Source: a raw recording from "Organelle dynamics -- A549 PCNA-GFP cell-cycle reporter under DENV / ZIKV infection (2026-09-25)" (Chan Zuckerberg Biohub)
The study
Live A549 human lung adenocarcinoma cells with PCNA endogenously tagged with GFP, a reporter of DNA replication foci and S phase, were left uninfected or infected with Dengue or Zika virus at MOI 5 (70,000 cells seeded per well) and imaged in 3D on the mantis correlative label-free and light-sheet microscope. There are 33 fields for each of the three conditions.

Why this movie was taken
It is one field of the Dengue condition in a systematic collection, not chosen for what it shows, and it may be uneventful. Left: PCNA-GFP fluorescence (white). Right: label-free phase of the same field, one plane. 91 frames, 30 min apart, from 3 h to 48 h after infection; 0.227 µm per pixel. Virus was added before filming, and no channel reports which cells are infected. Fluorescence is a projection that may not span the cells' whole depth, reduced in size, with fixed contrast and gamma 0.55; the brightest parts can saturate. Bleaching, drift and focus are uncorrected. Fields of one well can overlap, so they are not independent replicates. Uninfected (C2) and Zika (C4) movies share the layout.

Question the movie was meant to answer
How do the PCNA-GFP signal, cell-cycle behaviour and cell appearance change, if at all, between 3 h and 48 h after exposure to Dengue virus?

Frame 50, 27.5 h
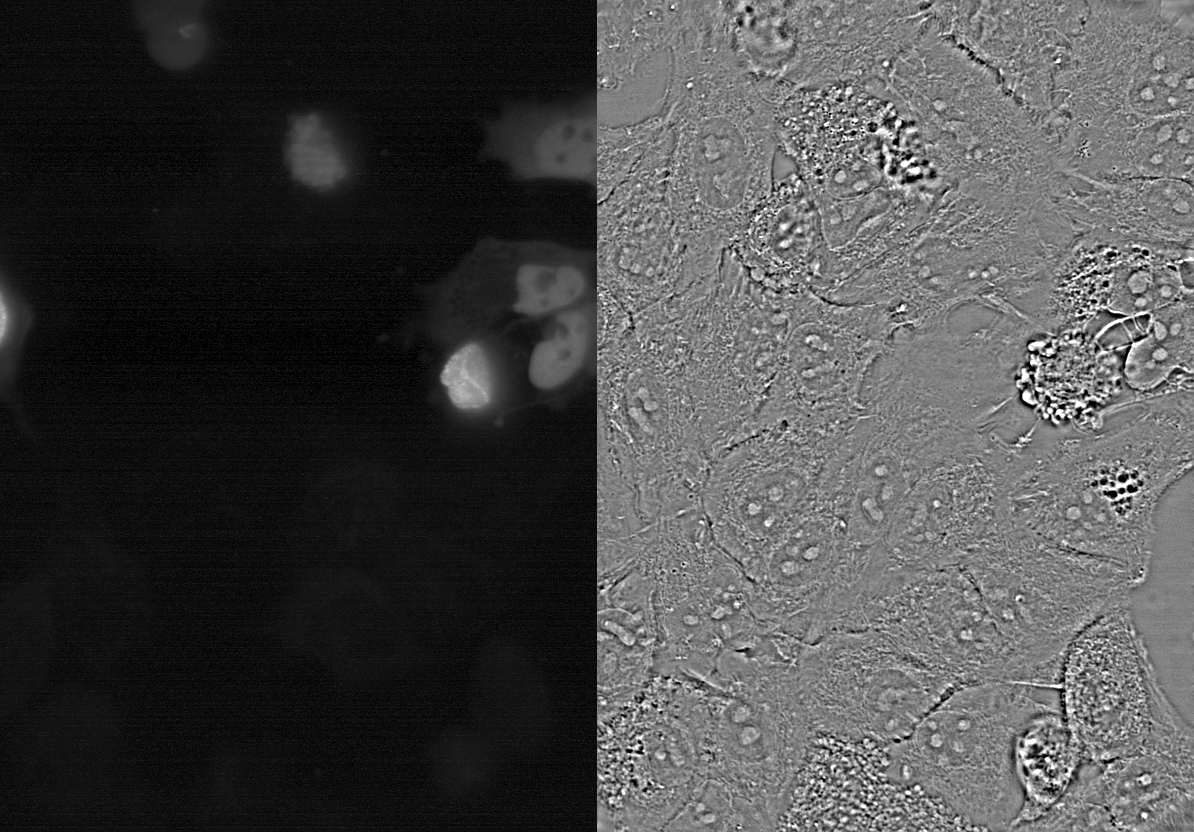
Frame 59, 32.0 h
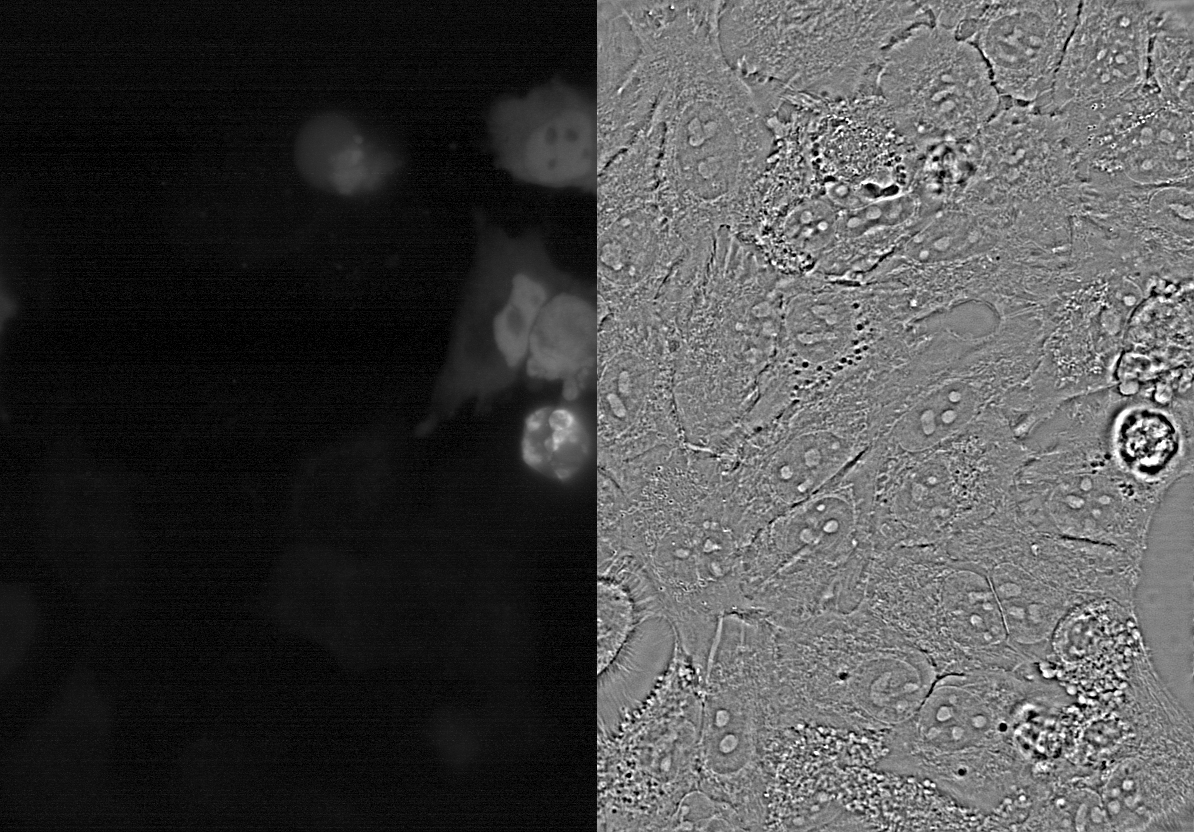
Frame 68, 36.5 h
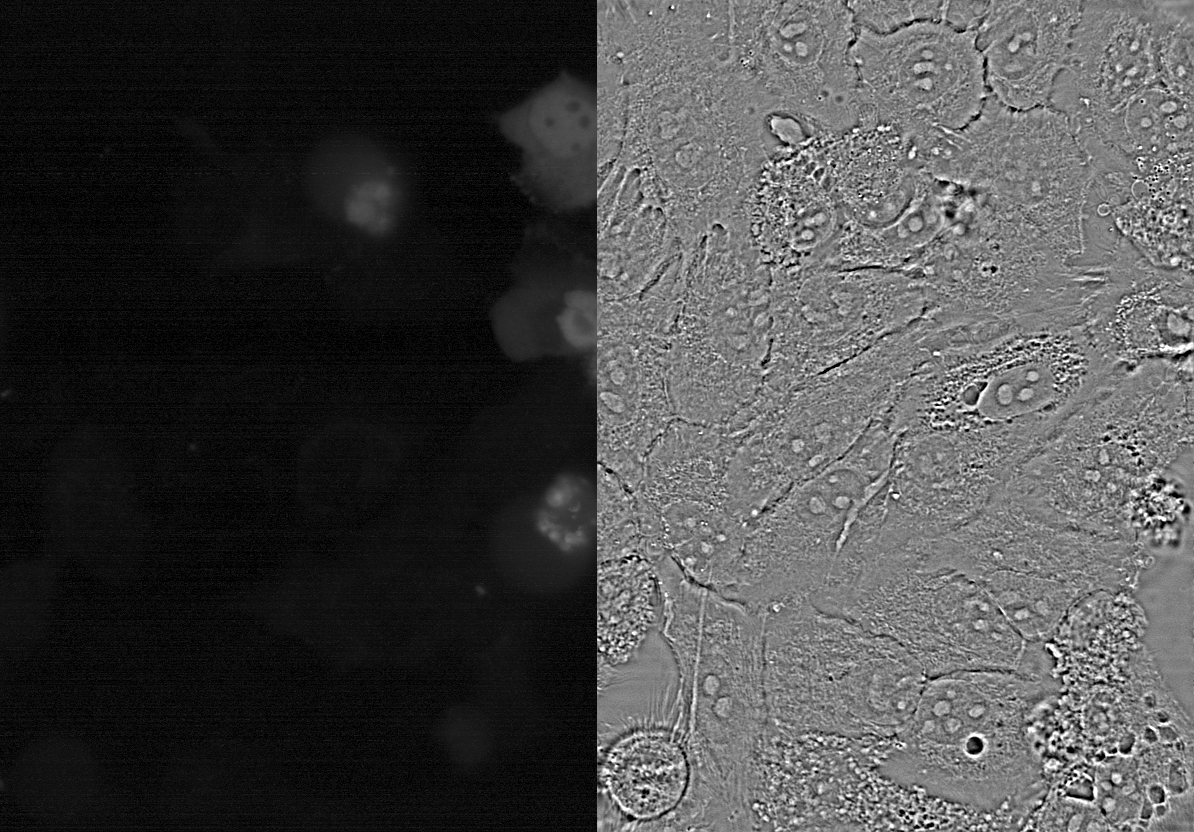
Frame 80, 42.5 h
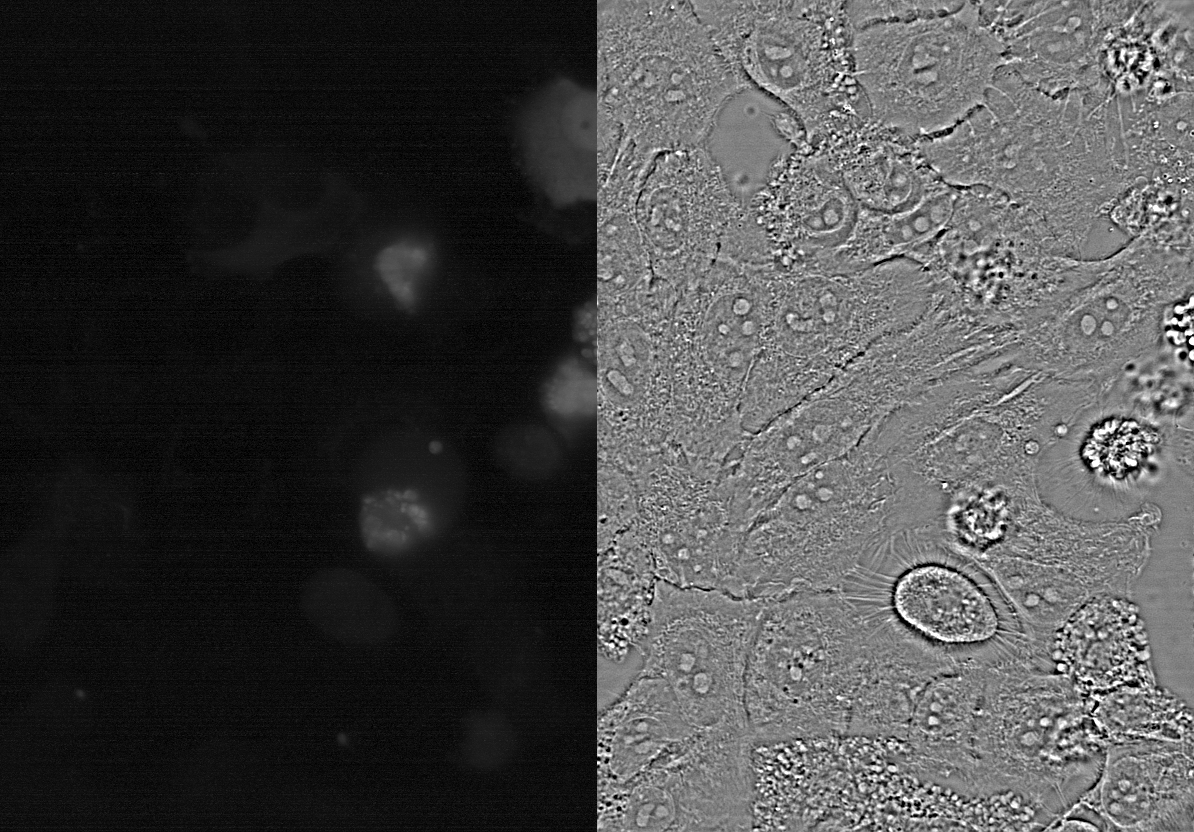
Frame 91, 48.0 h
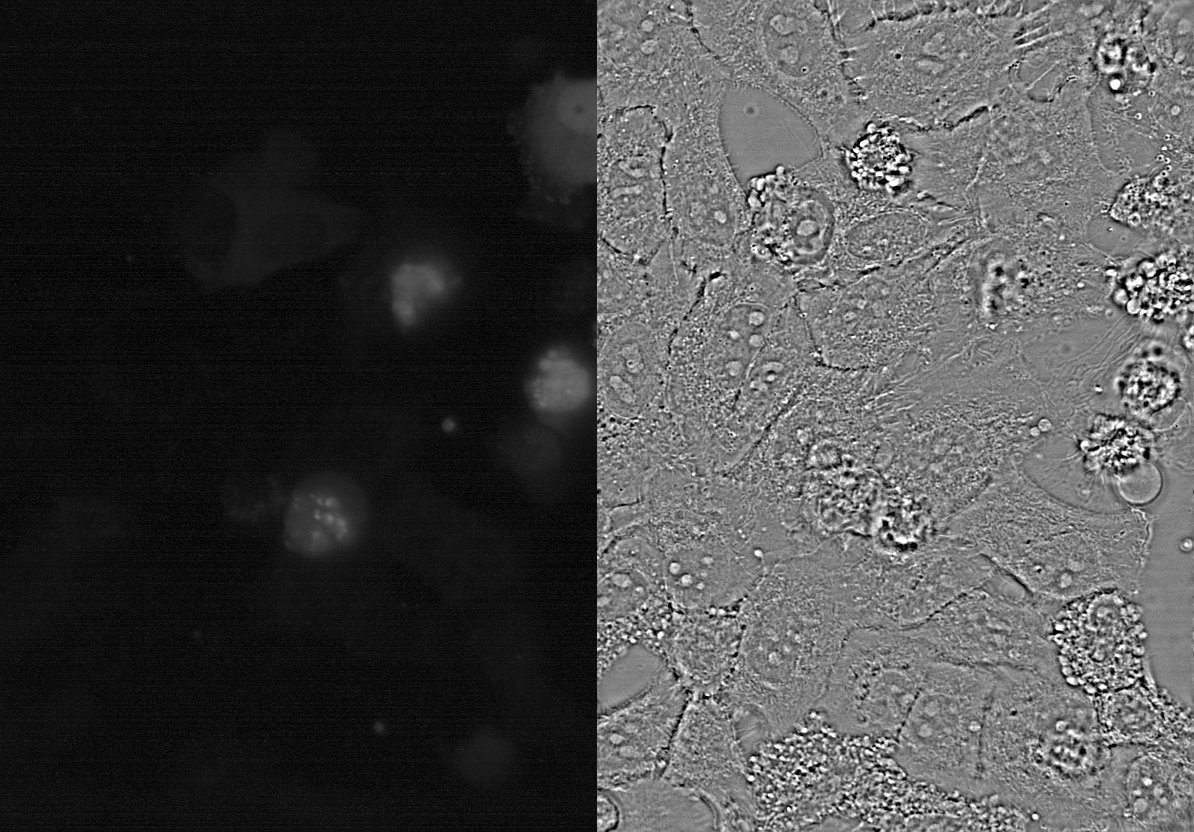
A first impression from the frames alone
A dead cell is carried a long way across the sheet, and stops as its neighbour collapses. Seen: from about 36.5 h to 45 h the speckled body moves steadily away from the right-hand gap toward the field centre, over roughly a third or more of the field width. It then stays nearly still to 48 h. Other dead bodies do not share this path; the upper one creeps the other way, so stage drift is a poor explanation. The dim balloon beside the body also changes side, as if the body rotates. It stops at about the time (45.5 h) that an adjoining dim cell contracts into a granular mass on retraction fibres, and very faint specks lie in that mass at 46.5 and 48 h. Established: epithelial cells can hold, push or engulf apoptotic neighbours. Inference: a living cell attached to or engulfed the corpse, crawled with it, and then died. Sheet flow or loose rolling could also move it. If infected corpses are carried, this could spread viral material locally.

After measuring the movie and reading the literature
A dead cell moves inward across the sheet
In a dengue-exposed sheet of lung cells, one dead cell moved about 50 micrometres inward from the sheet's edge in about eight hours while the nearest trackable living nucleus moved slightly the other way; what moved it is untested.

What could not be tested comes first: one phase plane and a projected nuclear reporter cannot show whether the corpse lies on, between or inside cells, no channel marks infection, and the uninfected fields offered no comparable corpses. Mechanism and virus dependence are therefore open.

What is seen is one dead cell. A tagged cell in the centre of the sheet dies at 27.5 h, breaks up, rounds at the right edge and swells a dim balloon. Between 36.5 and 43.5 h it moves 46.9 µm inward at 6.7 µm/h, then only 4.6 µm net in the last four hours. It is the only one of 21 tracked textured objects in this movie to move more than 20 µm in 8 h. Drift is excluded: the summed whole-frame shift is about 4 px against about 230 px, a corpse in the gap stays put, and the nearest trackable nucleus moves 21-36 px the opposite way. The balloon changes side, which fits turning, though a tilt seen in projection would look alike.

The first reader's carrier cell is not supported. No nucleus was found travelling with the body, and the cell that collapses lies ahead of it. When that cell contracts at 45.5 h the body is not pulled along at once, and the specks appear in that same frame, fitting the cell's own material. The timing is less decisive than it looks, however. The body slows at 43.5-44.0 h, and texture at the collapse site starts to rise at 44.0 h; the body also shifts about 4 µm toward the collapsed cell by 47 h.

Inward transport by the surface of living edge cells fits best, at about 45%. The body leaves the leading edge while that edge, from 40 h, hardly moves; it passes the nearby nucleus and rests where visible borders meet. Several measurements weaken this. About 15 µm of the path falls while the cell below divides, the edge itself pulls back 3-4 µm early on, and the speed is about 25 times below that of beads on fibroblasts. Shoving by dividing or dying neighbours remains a serious rival.

Elsewhere, 1 of 5 movies has a similar run: a Zika-field body moving about 39 µm to beside a nucleus. A second dengue field is a partial match, since most of its body's 25 µm comes as a neighbour dies, and it then drifts back.

No paper comes with the record. The nearest one opened shows epithelial arms pushing apoptotic cells in zebrafish embryos. What is left as new is a single, slow, long run in cultured, dengue-exposed cells.

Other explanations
1. Shape changes of neighbours (a cell rounding up at frame 74, a division at frames 80-81) shove or pull the body: about 20%. For: the fastest steps fall at the division, and the C3_0218 jump falls at a neighbour's death. Against: steady movement of 2-5 µm per frame outside those events.
2. Neighbours push it with protrusions: about 13%; not separable here.
3. It is internalised and moved within a cell: about 10%. For: the Zika body ends beside a nucleus with fading contrast. Against: the main body passes the nearby nucleus and keeps its balloon to 48 h.
4. A carrier cell crawls with it and then dies (first reader): about 5%. For: the body slows as the neighbour's texture begins to rise, and later shifts about 4 µm toward it. Against: no co-moving nucleus was found; the neighbour lies ahead of the path; its contraction does not pull the body at once.
5. Passive rolling or medium flow: about 5%. For: rotation. Against: the gap corpse stays still.
6. Sheet flow or drift: about 2%.

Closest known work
Nearest: PMC13522565 (opened, passages). In zebrafish embryos, epithelial arms push apoptotic cells and drive their movement and dispersal. Same: epithelial cells move dead cells. Differs: basal surface, embryo, no virus, protrusions seen directly. Left as new: one slow run of about 50 µm in a cultured, virus-exposed human epithelial line, mechanism unknown.
PMC5299216 (opened, passages): beads move rearward on lamellipodia at 46.6 nm/s; differs in size, cell type and speed.
PMC2518865 (opened, passages): papillomavirus particles ride retrograde flow on protrusions; differs in cargo and scale.
PMC10837083 and PMC5712531 (abstracts only): epithelial cells engulf infected or apoptotic cells; no transport across a sheet.
Searches 24, 34 and 36 gave no paper on corpse transport in dengue- or Zika-exposed A549 cells.

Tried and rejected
A first corpse tracker missed the main body and was discarded. The second found it but also follows living granular cells, so it gives no corpse rates by condition. Template tracks of the granular cell and the dim northern nucleus had low correlation and were not used; leading-edge values at frames 66 and 90 are unreliable. The first drift script failed and was redone. Swallowed corpse as the source of the specks was rejected: they appear in the collapse frame while the body stays outside. My earlier claim that the body clearly stopped 1.5 h before its neighbour began to change was withdrawn, because texture at that site rises from frame 83. C3_0218 was downgraded from a repeat to a partial match.
Data form: a projection or excerpt cannot create a 50 µm path in the plane, and both channels show it, though phase and fluorescence centres differ by about 10-30 px. Projection can mislead on height, on contact and on rotation (a tilt could look like the balloon changing side). Sampling every 30 min hides quick jumps.

